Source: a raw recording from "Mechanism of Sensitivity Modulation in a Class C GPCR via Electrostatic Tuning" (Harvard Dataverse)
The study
The authors use single-molecule FRET to study the mouse calcium-sensing receptor (CaSR), a dimeric class C GPCR. An unnatural amino acid at residue 451, on the upper lobe of the Venus flytrap domain, was click-labelled with a mixture of Cy3 (donor) and Cy5 (acceptor) on HEK293T cells. Receptors were then solubilised in detergent and tethered to a coverslip by a C-terminal tag.

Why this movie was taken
It is one of four sample fields, one per ligand condition: 3 mM EDTA (ligand-free control), 5 mM L-Trp (this one), 10 mM Ca2+, and both ligands. Nothing is recorded as added during filming. TIRF, 100x, donor excitation (inferred). Three panels show the same area: donor (green), acceptor (magenta), merge. An isolated spot is typically one receptor; not all carry both dyes. More acceptor relative to donor means closer dyes, but bleaching and blinking also change brightness. 300 frames, each the mean of 3 raw frames; about 90 ms per frame and 27 s in all if exposure was 30 ms (inferred). This is a cropped excerpt from the start, smoothed, enlarged and background-subtracted; acceptor is displayed 2.4x brighter. Bleaching, drift and donor leakage are uncorrected. Pixel size unknown.

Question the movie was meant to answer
With L-Trp alone, what donor and acceptor signals do individual receptors give, and do they change over time?

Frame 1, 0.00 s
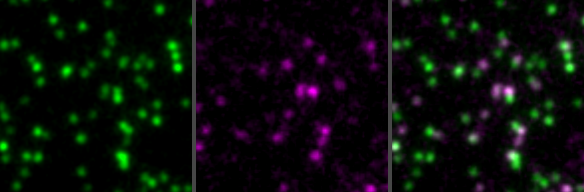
Each isolated spot is probably one calcium-sensing receptor, taken out of its membrane and held at the coverslip by its C-terminus. The receptor is a dimer. Each protomer carries a Venus flytrap domain, joined through a cysteine-rich domain to seven transmembrane helices. From other work, extracellular Ca2+ drives activation, while L-Trp binds in the cleft between the flytrap lobes and mainly strengthens the response to Ca2+. Activation brings the two flytraps into a new arrangement, so a donor on one upper lobe and an acceptor on the other report the distance between protomers. The experiment asks which arrangements amino acid alone permits, and whether single receptors switch between them.

L-Trp is already present, so these receptors have probably equilibrated with it. Many show donor with little or no acceptor signal, as expected if random labelling gave two donors, left one protomer unlabelled or supplied a dark acceptor; widely separated dyes could look similar. A minority give both signals, consistent with energy transfer, and a few near the centre have strong acceptor emission, suggesting closer dyes. The acceptor display is boosted, however, and some neighbours overlap. One frame shows this variety but cannot separate conformation from labelling, or reveal any switching.

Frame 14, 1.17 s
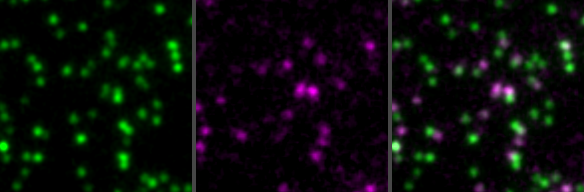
One dual-labelled receptor below centre loses its acceptor signal between about 0.8 and 1.0 s while its donor brightens, and it remains donor-dominated at 1.17 s. This opposite change supports genuine energy transfer in this receptor: once the acceptor no longer takes up the energy, the donor emits it instead. The near-complete acceptor loss probably reflects Cy5 bleaching or entering a dark state. Flytraps separating to a low-transfer arrangement could look similar, and only later recovery of the acceptor could argue against permanent bleaching.

Several other receptors lose donor output without an acceptor gain. By about 0.5 s one up and to the left of centre has dimmed, and an isolated donor-only receptor near the right edge has gone completely dark. By about 1 s the upper part of the pair well below centre and a receptor to the right of and below centre have also dropped to lower donor levels. Cy3 bleaching or darkening, in some cases of an overlapping second donor, is more likely than a flytrap rearrangement.

The strongly transferring receptors at the centre keep high acceptor emission. Most others hold their signal type, with flicker, so this second shows no widespread, synchronous change in the L-Trp population.

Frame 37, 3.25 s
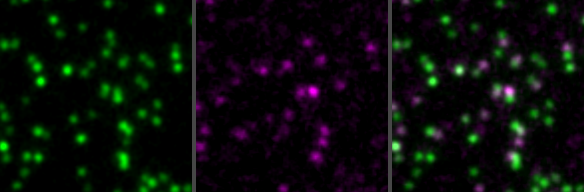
Individual receptors keep changing independently. Between 2.17 and 2.53 s, the left of the two strongly transferring central spots loses about half of its acceptor emission while its donor brightens. Both changes are confined to the upper part of this elongated spot; the acceptor signal that remains comes from its lower part. Two overlapping receptors therefore fit best, the upper one losing its Cy5 and the lower one still transferring energy. A single receptor moving to a lower-transfer arrangement would not shift the remaining acceptor emission, and what remains exceeds donor leakage. The right central spot stays high. Over the same interval a receptor at the lower right edge also loses its acceptor and becomes donor-dominated, most simply Cy5 bleaching or darkening.

Between 2.89 and 3.25 s, the top member of the upper-right trio loses most of its donor signal without an acceptor gain, keeping a weaker acceptor signal. One receptor in the cluster beside it goes dark; Cy3 bleaching or blinking fits better than flytraps closing. At the very end two receptors left of centre instead flash in donor without losing acceptor signal, probably through dye photophysics.

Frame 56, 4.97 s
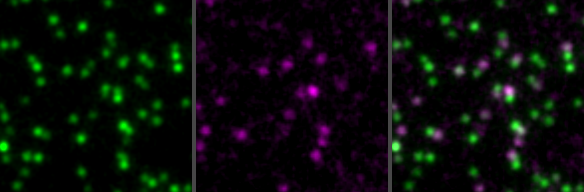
The receptors' donor output changes more than their energy transfer over this interval. The two receptors left of centre that flashed at 3.25 s are back at their usual donor level by about 3.4 s, so each flash lasted only one or two frames, and the lower one flashes again near 3.9 and 4.9 s. The upper one keeps its acceptor signal, so Cy3 photophysics or a passing overlapping dye fits better than flytraps moving together. The upper part of the pair well below centre drops to a lasting lower donor level at 3.3–3.5 s while its acceptor persists, as expected if one overlapping donor was lost.

The donor near the right edge that emitted at the start and went dark by 0.5 s returns by about 4.5 s, at its original place and brightness. Recovery from a long Cy3 dark state explains this better than fresh attachment. One receptor above and left of centre brightens in donor for about a frame at 4.9 s without an evident acceptor loss, again a flicker.

The right central spot keeps high transfer, and the lower part of the left one keeps its intermediate acceptor signal. No receptor here shows a clear reciprocal switch, so these seconds give no firm evidence of flytrap rearrangement in L-Trp alone.

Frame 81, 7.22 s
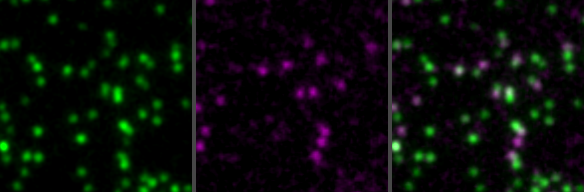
Individual receptors now show the clearest reciprocal changes so far. One just below and left of centre doubles its already visible acceptor emission at about 5.5 s while its donor falls by about a quarter. It stays high for about 1.1 s, then loses its acceptor by 6.68 s as the donor rises above its starting level. Against that unquenched donor, transfer efficiency went from about 0.3 to about 0.5. The acceptor gain is centred on the same spot, so the flytraps may have moved closer, making this the best candidate yet for a conformational switch in L-Trp alone. The acceptor rose more than the donor loss predicts, however, so altered Cy5 photophysics may contribute. The abrupt end resembles Cy5 bleaching or darkening.

The right central spot drops to intermediate acceptor emission at about 6.4 s as its donor brightens. It may have reached a lower-transfer arrangement, or one of two overlapping receptors may have lost its Cy5. A receptor at the bottom edge swaps acceptor for donor at about 6.9 s.

Elsewhere, a donor-only receptor near the top falls to half brightness at about 6.0 s, as if one of two Cy3 dyes was lost, and one at the upper left goes dark by 6.6 s. A lower-left receptor loses both signals at about 7.1 s, as expected when Cy3 stops feeding Cy5.

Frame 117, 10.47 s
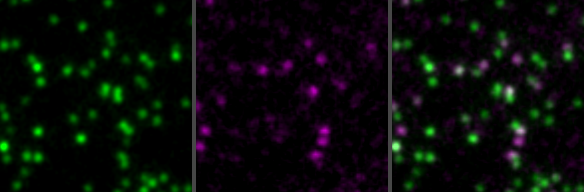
The left central spot ends its energy transfer: its remaining acceptor signal vanishes at about 7.7 s while its donor brightens, and it stays donor-dominated to 10.47 s. Both changes lie in the lower part of the spot, whereas the earlier loss lay in the upper part. Two neighbouring receptors that lost Cy5 one after the other explain this best, so the two steps give no evidence of an intermediate flytrap arrangement. The right central spot still transfers, with fluctuating acceptor emission.

Other receptors mainly change donor output. Two above centre, briefly dim around 7.2 s, recover by 7.5 s without acceptor signal of their own, as blinking would. One nearby drops at about 7.8 s to a lower donor level and keeps most of its acceptor, perhaps by losing an overlapping donor. A donor-only receptor at the upper left falls to half brightness at about 7.3 s. The lowest member of the upper-right trio goes dark at about 9.7 s, and a receptor near the bottom, left of centre, by 9.93 s. A receptor at the lower right edge, whose acceptor was lost earlier, halves in donor at about 9.75 s. None gains acceptor, consistent with single Cy3 dyes bleaching or going dark.

Most dual-signal receptors persist, so L-Trp alone still shows no coordinated shift.

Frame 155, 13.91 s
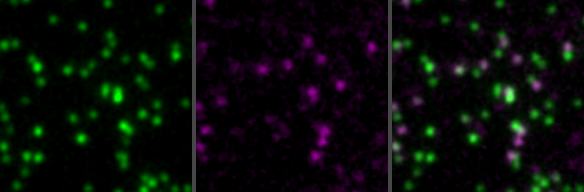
Most receptors hold the signal type they had at 10.47 s, and none shows a clean, lasting exchange of donor for acceptor. L-Trp-equilibrated receptors therefore look mostly steady on this timescale, although arrangements interchanging faster than a frame would be averaged together.

The main exception is a receptor at the lower left edge. Its donor stays bright until about 12.2 s apart from a brief dip at 11.65 s, is dim for roughly half a second, recovers from about 12.9 s and drops again at 13.7 s. Its acceptor does not rise when the donor falls, so Cy3 blinking, perhaps in an overlapping second dye, fits better than flytraps moving.

Two other donors change once. The lower part of the pair well below centre halves at about 10.55 s, and a donor-only receptor near the bottom goes dark at about 12.2 s, again consistent with Cy3 loss.

A receptor right of centre shows clear acceptor emission throughout, with frame-to-frame flicker and at most a slight rise near 12–14 s; its donor does not fall, so nothing indicates closer flytraps. The right central spot ends with much brighter donor, but the brightening comes from its lower side, away from the acceptor-emitting part. An overlapping donor is therefore likelier than a lower-transfer arrangement.

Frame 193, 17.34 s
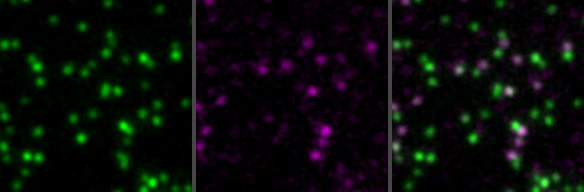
Donor dyes, not flytraps, account for most changes here. At about 14.1 s the right central spot loses the intensely emitting donor on its lower side in one step, while the upper part keeps its own donor and clear acceptor emission through 17.34 s. An overlapping donor emitter that bleached or went dark fits best. At about 14.3 s a donor-only receptor left of and below centre also drops to a lower level.

The dual-labelled receptor left of and above centre brightens in donor at about 15.1 s and settles by 15.9 s without losing acceptor, favouring Cy3 photophysics or a passing dye. A donor-only receptor to its left dims for a frame or two at 15.08 and 16.80 s and recovers each time, as blinking would.

Right of centre, one of two neighbouring donors goes dark at about 16.1 s, while the acceptor-bearing receptor beside it keeps both signals; its Cy3 still feeds its Cy5. Near the bottom edge, the receptor whose acceptor was lost earlier loses its donor at about 16.6 s. A strong acceptor emitter below and right of centre brightens further in acceptor from about 16.3 s with no donor loss, which points to Cy5 photophysics rather than closer flytraps.

The other dual-signal receptors mostly persist, so L-Trp alone still produces no clear reciprocal switch here.

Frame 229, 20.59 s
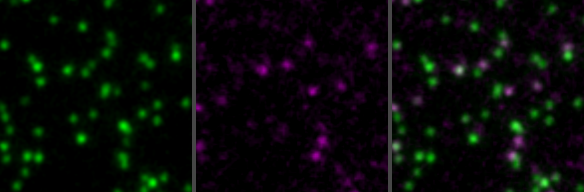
Loss of dye signal dominates this interval, but one receptor gives a clean reciprocal change. Near the lower left edge, a dual-labelled receptor loses its acceptor at about 19.1 s as its weak donor brightens, then stays donor-dominated to 20.59 s. It was therefore transferring energy until its Cy5 probably bleached or went dark; a flytrap separation would more likely leave some acceptor signal.

Two other receptors lose transfer without donor gain. A strong acceptor emitter below and right of centre goes dark at about 17.7 s, and its donor shoulder fades too. Another, above and right of centre, loses acceptor and faint donor together at about 19.1 s. Loss of Cy3, the energy source, fits both.

The right central spot's donor falls in one step at about 19.0 s by the output of a single Cy3, while its acceptor barely changes. The lost dye was therefore feeding little or no energy to that acceptor. An overlapping receptor fits well: one that lost its Cy5 at 6.4 s, raising its donor, and now loses its Cy3. The apparent rise in transfer needs no flytrap movement.

A donor-only receptor at the upper left edge vanishes at about 18.5 s, and the lower right edge receptor loses its last donor at about 20.4 s, as expected for Cy3 bleaching or blinking.

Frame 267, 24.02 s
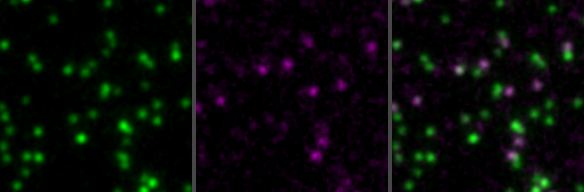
Donor loss dominates again, mostly in receptors that show no acceptor signal of their own, so it says nothing about flytrap movement. One receptor above and left of centre goes dark between 20.59 and 21.13 s. Another, near the upper left, falls to half its donor level at about 22.1 s and holds it. That single step suggests two Cy3 dyes, one now bleached or dark, on one dimer or on overlapping receptors. One member of the lower-right cluster goes dark at about 22.7 s, and a receptor just below the upper-left one vanishes by 23.8 s. Their differing times fit independent dye bleaching or blinking. The lowest member of the trio above centre dims at about 23.3 s, recovers by 23.75 s and dims again by 24.02 s, which is blinking.

A dual-labelled receptor at the lower left edge loses its acceptor at about 21.2 s while its donor also drops by less than one dye's output. Loss of the Cy3 feeding Cy5 fits better than flytraps separating, which should brighten the donor; the donor that remains probably belongs to another dye.

The faint-donor receptor left of centre keeps a steady mean acceptor signal with only frame-to-frame flicker. Most other dual-signal receptors persist, so L-Trp alone still gives no convincing switch here.

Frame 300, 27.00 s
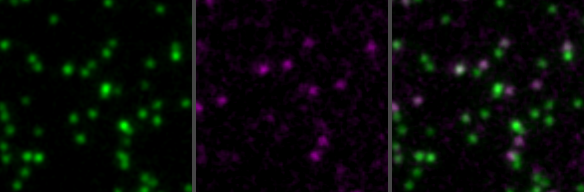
The receptors end the recording with more stepwise donor losses and no clear reciprocal switch. The receptor left of and below centre that lost its acceptor at about 1 s halves in donor at about 24.6 s, consistent with one of two Cy3 dyes bleaching or going dark. Two donors plus the earlier Cy5 make three dyes, more than the two labels of one dimer, so two receptors probably overlap there. The top member of the trio above centre loses its donor by 26.01 s, while the acceptor-bearing middle member persists. One member of the pair to its right, a donor-only receptor at the lower left and a bright donor in the lower-right cluster all drop between 26.55 and 27.00 s, again without matching acceptor gains.

The trio's lowest member goes dim again from about 24.65 to 25.1 s and recovers, so its Cy3 keeps blinking. The dual-labelled receptor left of and above centre flashes in donor for a single frame at 26.01 s while its acceptor persists, again favouring dye photophysics or a passing dye.

Across 27 s, most dual-signal receptors either keep transferring or lose a dye. The acceptor rise at about 5.5 s remains the best candidate for flytrap movement in L-Trp alone; averaged frames could hide faster switching.

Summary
Each isolated spot is probably one solubilised CaSR dimer whose flytraps were randomly labelled. Cy3 on one upper lobe can pass energy to Cy5 on the other, so acceptor relative to donor reports flytrap spacing while both dyes are working. From other work, L-Trp binds between the flytrap lobes and strengthens the response to Ca2+; in cryo-EM without Ca2+ it gave one closed but inactive dimer arrangement [PMC8115157].

Receptors began already exposed to L-Trp. Many gave donor alone and a minority gave both signals, a few strongly. They then changed one by one. Reciprocal acceptor losses at about 1.0, 2.4, 6.4, 6.6, 6.9, 7.7 and 19.1 s confirmed energy transfer in individual receptors, and most simply reflect Cy5 bleaching or darkening. One receptor doubled its acceptor as its donor fell by about a quarter (about 5.5 s), the best candidate for flytraps moving closer. Stepwise donor losses and blinking occurred throughout. By 27.00 s fewer dyes emitted, but several receptors above centre, at centre and below it still transferred energy.

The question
The movie answers this partly. It shows that receptors in L-Trp alone differ: many emit only donor, some both, and a few strong acceptor with faint donor (0.00 s). Signals do change over time, independently between receptors. Most changes are losses or blinking of one dye, often in steps of one Cy3's output (5.96, 9.66, 22.1, 24.6 s). Several dual-signal receptors keep their acceptor throughout (0.00, 10.47, 20.59 and 27.00 s). Only the rise at about 5.5 s clearly suggests a move to higher transfer, and Cy5 photophysics could contribute. Acceptor rises with little donor loss also occur in the EDTA and the Ca2+ plus L-Trp sample fields, so one such event cannot be credited to L-Trp. The movie gives no corrected FRET values, cannot resolve switching faster than a frame, and one field per condition cannot show what L-Trp itself changed.

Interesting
The left central spot lost acceptor in two steps, at about 2.4 and 7.7 s, with donor brightening each time. The first step lay in the upper part of the spot and the second in the lower part, so two neighbouring receptors lost Cy5 in turn rather than one visiting an intermediate arrangement; confidence is moderate to high. The right central spot probably also held more than one receptor: its acceptor step at 6.4 s was followed at 19.0 s by loss of one Cy3 that barely affected the remaining acceptor. Apparent intermediate transfer in crowded spots therefore needs sub-spot localisation first.

The receptor below and left of centre held high transfer for only about 1.1 s (5.5 to 6.6 s), with efficiency rising from about 0.3 to 0.5 judged by its donor. L-Trp might permit brief close arrangements. Confidence is low from one event, because the acceptor rose more than the donor loss predicts. Compare dwell times across many receptors in EDTA, L-Trp, Ca2+ and both, with alternating Cy5 excitation.

A donor near the right edge went dark by 0.5 s and returned at 4.5 s in the same place at the same brightness. A Cy3 dark state can therefore probably last about 4 s, so a receptor going dark late in the movie need not have bleached; confidence is moderate, and longer recordings would test it.

